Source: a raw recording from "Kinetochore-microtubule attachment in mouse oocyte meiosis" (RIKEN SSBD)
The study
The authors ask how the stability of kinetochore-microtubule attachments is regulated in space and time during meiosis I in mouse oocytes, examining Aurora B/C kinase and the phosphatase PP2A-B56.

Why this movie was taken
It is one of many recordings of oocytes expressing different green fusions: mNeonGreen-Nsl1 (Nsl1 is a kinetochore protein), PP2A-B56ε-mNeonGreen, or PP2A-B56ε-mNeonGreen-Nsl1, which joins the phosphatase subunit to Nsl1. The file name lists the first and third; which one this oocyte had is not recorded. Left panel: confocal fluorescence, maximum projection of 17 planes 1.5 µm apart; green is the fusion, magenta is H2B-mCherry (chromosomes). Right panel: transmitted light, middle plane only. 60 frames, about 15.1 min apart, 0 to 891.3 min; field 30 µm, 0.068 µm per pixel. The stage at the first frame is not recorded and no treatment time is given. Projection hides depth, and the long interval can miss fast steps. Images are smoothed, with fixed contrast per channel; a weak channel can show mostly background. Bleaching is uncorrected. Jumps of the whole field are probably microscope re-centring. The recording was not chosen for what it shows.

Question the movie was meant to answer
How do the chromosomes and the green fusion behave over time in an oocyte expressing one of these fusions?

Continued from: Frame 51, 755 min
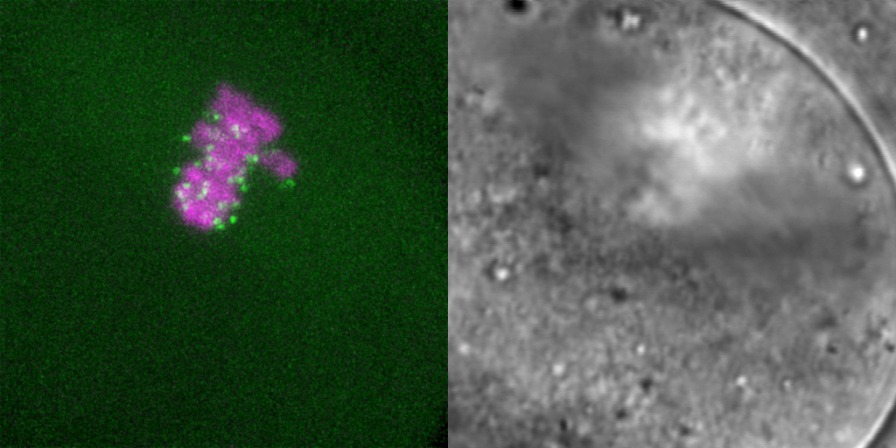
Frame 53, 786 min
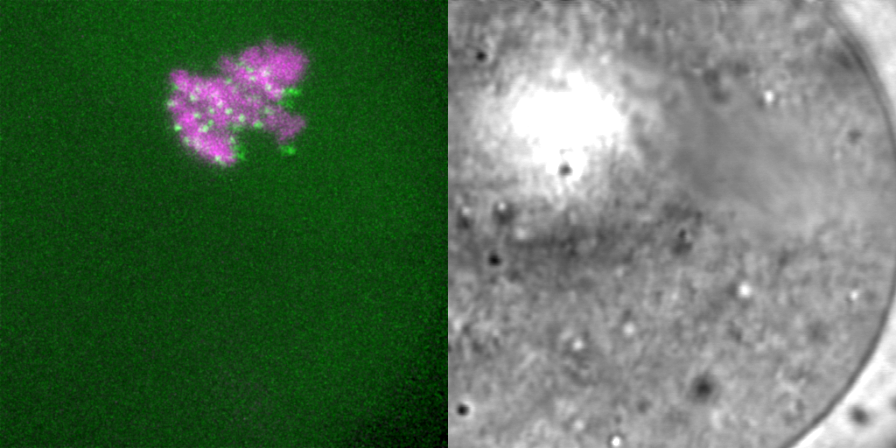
The dividing cell still holds its sister chromatids together in meiosis II, but its plate is probably tilting out of the side-on view. The H2B-mCherry mass widens from about 5 or 6 µm to 7 µm at 770 min, then becomes a notched, two-lobed patch roughly 10 by 8 µm. Fusion foci now spread over the face of one lobe, as expected of a plate seen obliquely. Loosening of the plate could contribute, since tilt alone does not readily explain the notch.

The outlying chromosome overlaps the main mass at 770 min, but by 786 min one again projects beside the notch, with foci on its outward side. If it is the same chromosome, it has probably not congressed.

Other foci still stand just off the chromatin on that side, facing the smooth, granule-poor zone, so pull towards one pole probably persists. No second set departs, which fits, but does not prove, the metaphase II arrest known in unfertilised eggs.

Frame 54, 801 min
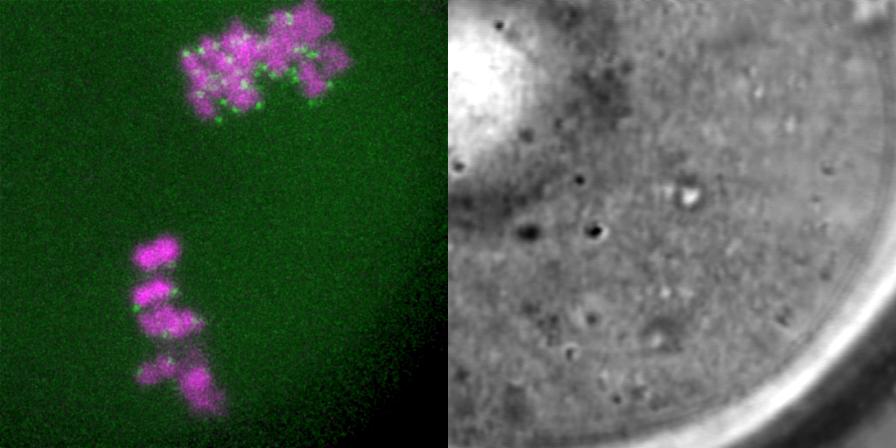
The followed chromosomes stay together in meiosis II, and a second chromosome set has come into view about 19 µm away, probably the partner homologues last seen leaving at anaphase I. Simple sideways movement of the field would have put this set in view at 786 min too, so the cells probably rolled or were refocused. Sister separation in anaphase II is less likely, because the original set keeps its two-lobed shape, its many fusion foci and about the same area and H2B-mCherry signal. It is if anything longer, at about 13 µm.

The newcomers form five or so dense, unevenly spaced clumps in a narrow row about 14 by 5 µm, with fainter and fewer foci. They could be an edge-on or partly sampled plate, or condensing chromatin without an ordered spindle. Greater depth could also dim their foci. In another oocyte of this dataset, polar body chromatin formed a similar narrow chain, so their condition alone would fit a polar body, against the large-polar-body reading of the followed set.

No membrane is resolved between the sets in this projection. The boundary seen from 453 min suggests that they lie in two cell bodies overlapping in depth, but incomplete division is not excluded.

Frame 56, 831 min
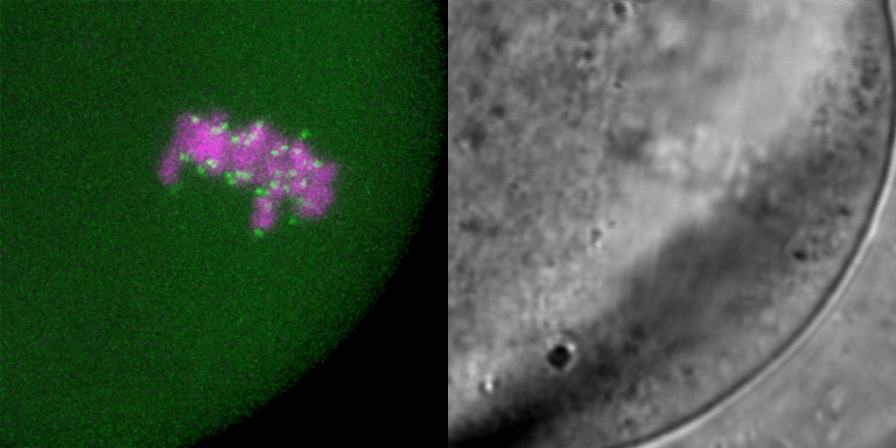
The meiosis II chromosomes stay together while the cell probably rolls. The plate-like set turns by about 20° by 816 min, and the line joining it to the second set swings about 30° in the same direction. The second set itself hardly turns and lies further away, with centres about 24 µm apart, so the two are not simply rotating in one plane. By 831 min the field has shifted to follow the original set, which alone would carry the second out of view, so its disappearance needs no biological loss.

At 816 min the second set forms a broader bar, at least 14 by 7 µm, with one chromosome projecting, so the five clumps described at 801 min were probably a partial view. Its H2B-mCherry signal is about as strong as the original set's, as expected of two equal halves of one anaphase I, and its outline resembles a second plate. It has few clear foci, as if less fusion remains on its kinetochores or it lies deeper. The cytoplasmic haze shows no gap between the sets, which cannot separate shared cytoplasm from overlapping cell bodies.

By 831 min the original set is again a bar, about 13 by 6 µm, between two smooth zones that are probably its spindle halves. At least one chromosome still projects, its focus outermost, so alignment remains incomplete. Sister sets have not visibly separated, consistent with metaphase II arrest.

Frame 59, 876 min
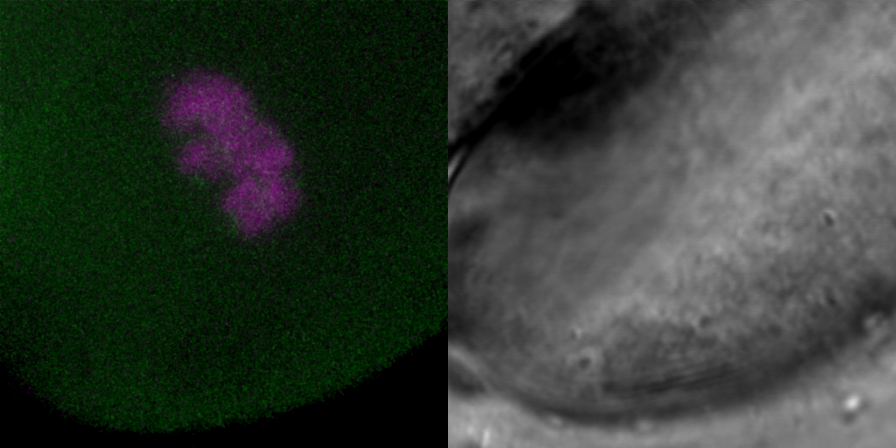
The meiosis II chromosomes stay together while the whole set keeps turning, probably with a rolling cell. The plate swings roughly 35 to 40° more, fastest between 846 and 861 min, but keeps its length of about 12 to 14 µm. One chromosome stands clear of it at 846 min, with a fusion focus at its edge, then touches or overlaps the main mass afterwards. Congression or a changed view could explain that, and at 876 min it still projects sideways.

Fusion foci are sharp at 846 min, faint at 861 min and unresolved by 876 min. H2B-mCherry also dims and blurs, so poorer focus or deeper tissue explains this better than kinetochores shedding the fusion, although real loss cannot be excluded. No sister sets separate and no nucleus is visible, which remains consistent with metaphase II arrest.

A second boundary again runs beside the chromosomes from 861 min, and with the rounded end of the cell restores the lens-shaped profile of 499 to 680 min. This supports two cell bodies pressed together, with the followed set in the lens-shaped one, although a cell-surface fold could look similar.

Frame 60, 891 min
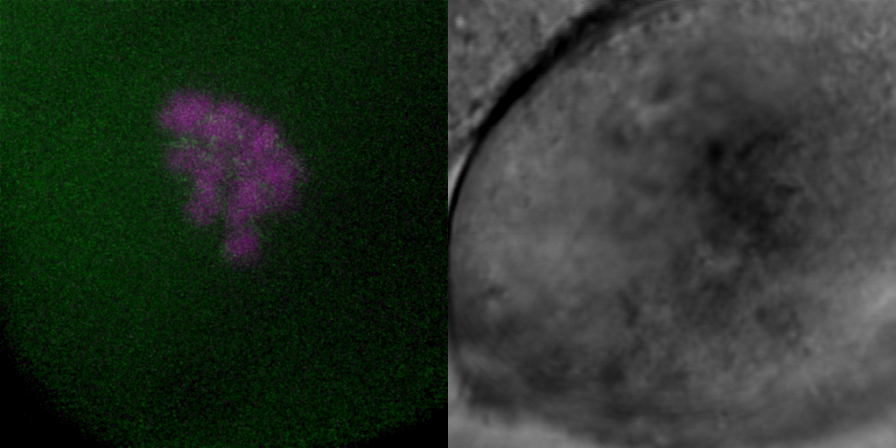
The meiosis II chromosomes remain one group without a nucleus, but their plate has probably tilted towards a face-on view. The bar about 6 µm wide at 876 min is now a fan roughly 10 by 12 µm, with separate arms along one side and one chromosome jutting about 3 µm beyond it. Real loosening could contribute, as no spindle marker shows its orientation. Faint fusion foci have returned among the chromosomes, supporting poor focus or depth, not shedding, as the cause of their loss at 876 min.

The second boundary is now a smooth, continuous arc with granular cytoplasm beyond it, and fusion haze lies on both sides. This favours two cell bodies in contact over a surface fold. Since the cortical set was followed from anaphase I and its cell has repeatedly measured about 25 µm thick, these chromosomes probably lie in a large polar body or the smaller half of an unusually equal division. The other cell was never seen whole, so this is not proven.

The recording ends with sisters not visibly separated, compatible with metaphase II arrest. The fusion reached kinetochores in both divisions and homologues separated about 6.5 hours after envelope breakdown; neither identifies the construct.

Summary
Meiosis separates homologous chromosomes first and sister chromatids later, using kinetochores to link chromosomes to spindle microtubules. The oocyte began in prophase I, with the fusion on probable clustered centromeres around the nucleolus. By 30 min the fusion had suddenly filled the nucleus and coated chromatin, and the envelope broke down between 30 and 45 min. Bivalents condensed by 60 to 76 min, then spread to about 26 µm by 121 min in a granule-poor region, probably the growing spindle. By 227 to 242 min most were parallel rods with foci at both ends, as expected of biorientation, but they stayed staggered while the spindle or the whole cell turned. They gathered into a band by 423 min, and homologues separated by 438 min, about 6.5 hours after breakdown. By 453 min a membrane cut in about 20 µm deep, enclosing the cortical set in a broad cell body. That set compacted by 468 min and, without visibly forming a nucleus, dispersed from 529 to 574 min. It then gathered into a rosette (619 to 680 min) and a bar (740 to 755 min), probably a metaphase II plate changing orientation. Sisters had not visibly separated by 891 min, compatible with metaphase II arrest. The set followed is probably in an unusually large polar body, though this is not proven.

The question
The movie answers this partly. The chromosome sequence is clear: prophase (0 min), dispersed bivalents (181 min), a late band (423 min), homologue separation (438 min) and regrouped meiosis II chromosomes (755 min). The fusion occupied probable centromere clusters at 0 min, stood at opposite bivalent ends by 181 and 423 min, and was again at kinetochores at 755 min. Its cytoplasmic haze fell almost to background by 302 min and returned in meiosis II, in this oocyte and one other of the set, so bleaching alone does not explain the fall. Because expression, focus, depth and bleaching vary, brightness cannot measure kinetochore loading. The movie does not show whether extra phosphatase stabilised attachments: the construct is unknown and microtubules are unlabelled. Three other oocytes of the dataset, also of unknown construct, separated homologues about 4.5 to 7 hours after envelope breakdown, so this timing is unremarkable.

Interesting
1. Homologues separated within 15 min of the compact band at 423 min, though many bivalents seemed bioriented about three hours earlier. Alignment may limit anaphase, or onset may follow a separate clock. Confidence is moderate in the sequence, low in cause. Test with faster imaging of a tubulin marker, Mad2 and a securin reporter.

2. The division was probably unusually equal: the cortical daughter measured about 25 µm thick, and both chromosome sets looked like bars of similar size and H2B-mCherry signal at 816 min. The furrow may have formed before the spindle pushed out the cortex. Confidence is moderate in the large body, low in cause. The second set's weaker foci would instead suit a polar body, or greater depth. Test with a membrane dye and whole-cell stacks.

3. No fusion was visible between the separating sets at 438 and 453 min, whereas two other oocytes of the dataset showed bright fusion at the central spindle and then the midbody. This could reflect a different construct, expression level or moment sampled. Confidence is low. Test by imaging anaphase every minute with each construct known.

4. At least one chromosome projected from the meiosis II group at 755, 786, 831, 846 and 891 min. If it is the same one, its attachment may be persistently faulty. Confidence is low without tracking. Test with 3D tracking, then cold-stable microtubule staining and chromosome counts.

